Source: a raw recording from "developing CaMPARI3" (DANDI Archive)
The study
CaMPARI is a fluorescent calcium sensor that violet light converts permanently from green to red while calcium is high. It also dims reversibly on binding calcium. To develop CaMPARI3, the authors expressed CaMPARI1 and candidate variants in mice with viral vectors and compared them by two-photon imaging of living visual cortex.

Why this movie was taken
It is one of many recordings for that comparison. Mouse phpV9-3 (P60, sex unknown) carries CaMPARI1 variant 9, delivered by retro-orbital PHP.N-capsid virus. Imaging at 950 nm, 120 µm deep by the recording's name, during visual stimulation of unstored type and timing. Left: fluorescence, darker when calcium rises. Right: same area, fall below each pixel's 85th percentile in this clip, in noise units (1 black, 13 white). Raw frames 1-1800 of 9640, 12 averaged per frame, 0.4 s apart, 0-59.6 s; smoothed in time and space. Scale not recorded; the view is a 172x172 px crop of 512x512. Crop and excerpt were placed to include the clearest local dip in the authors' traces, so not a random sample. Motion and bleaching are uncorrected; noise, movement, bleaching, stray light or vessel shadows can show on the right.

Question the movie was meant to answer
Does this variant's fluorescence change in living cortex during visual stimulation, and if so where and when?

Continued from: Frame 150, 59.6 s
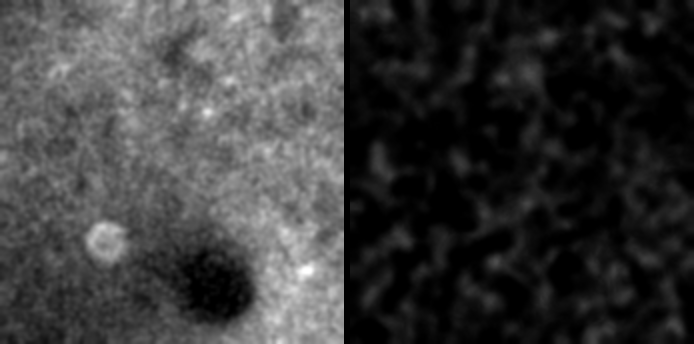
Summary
Neurons here carry CaMPARI1 variant 9, which dims when calcium binds it. Spiking admits calcium through voltage-gated channels; pumps and exchangers remove it, and the sensor brightens again. One ringed cell, probably a neuron with sensor-filled cytoplasm and a sensor-poor nucleus, dimmed beyond its surroundings and recovered six times, with a weak seventh. Relative to the neuropil it was about 28% low at 7.6 s, 19% at 15.2 s, 21% at 21.6 s, 14% at 29.6–32.0 s, 22% at 38.8–40.0 s, 26% at 46.8 s and 10% at 53.6 s. Recovery was incomplete before the second and third responses (still about 11% low at 11.6 s and 8% at 20.4 s) and nearly or fully complete by 26.8, 34.4, 43.2, 51.2 and 55.6 s. Dips lasting seconds suggest repeated spiking rather than single spikes, although CaMPARI1 releases calcium slowly [PMC6202339] and may prolong them.

The neuropil dimmed together near 4, 12, 20, 28, 36, 44 and 52 s, usually by 5–20%, and off that cycle near 34 s and at 56.8 s. Shared synaptic and axonal calcium could explain the 8 s cycle, but stimulus-linked blood flow could add to it; the drop at 56.8 s coincides with the largest tissue displacement and is probably movement. Separately, all tissue lost about an eighth of its light in the first 1.6 s, probably bleaching or a settling light source.

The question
Yes for change, probably for vision. The ringed soma beside the vessel dims reversibly, probably because its calcium rises. The best evidence is 7.2–7.6 s and 45.6–46.8 s, when its dip grows while the neuropil's eases or holds, and 38.8–40.0 s, when its dip stays deep after the field's has passed its peak. Frames at 20.8 and 36.0 s are weaker because the neuropil dims too. Neuropil dips are widespread but less certain in cause, and those along the vessel look more like wall movement.

Stimulus times are missing, so the movie alone cannot prove that vision caused this. However, the 8 s cycle also appears at the same times in another, deeper recording of this mouse, and at the matching phase in a mouse carrying another variant. It fits gratings shown for 4 s with 4 s of grey, one of the timings used in similar CaMPARI recordings [PMC9871923]. One cell in a crop chosen for its dip cannot establish how many cells respond.

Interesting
1. Neuropil dimming slightly precedes the soma's own dimming, by roughly half a second to a second, and the soma's dip often outlasts it, as after 4, 36 and 44 s. Shared input may recruit a cell that keeps firing, or the sensor may release calcium slowly. I am fairly sure of the order, but unsure of the cause, because gratings dim even calcium-insensitive GFP in visual cortex through blood flow [PMC12119086]. A calcium-insensitive reference dye plus cell-attached recording would test it.

2. The soma's response differs from round to round, strongest after 4, 36 and 44 s and weakest after 28 and 52 s. If successive stimuli moved in different directions, the cell's direction preference could explain this; adaptation or changing brain state could too. Confidence is low. Time-stamped, repeated directions would separate these explanations.

3. The vessel's clearest wall moves outward after the shared dips, on average by 3–4% of its distance from the lumen's centre, peaking about 2.5 s after the neuropil begins to fall. This could be dilation coupled to neural activity; penetrating arterioles in mouse sensory cortex widen by about 8% during stimulation [PMC8270975]. Only one side could be measured well, so displacement remains possible and confidence is moderate. Labelling plasma and measuring diameter alongside neuronal calcium would tell.

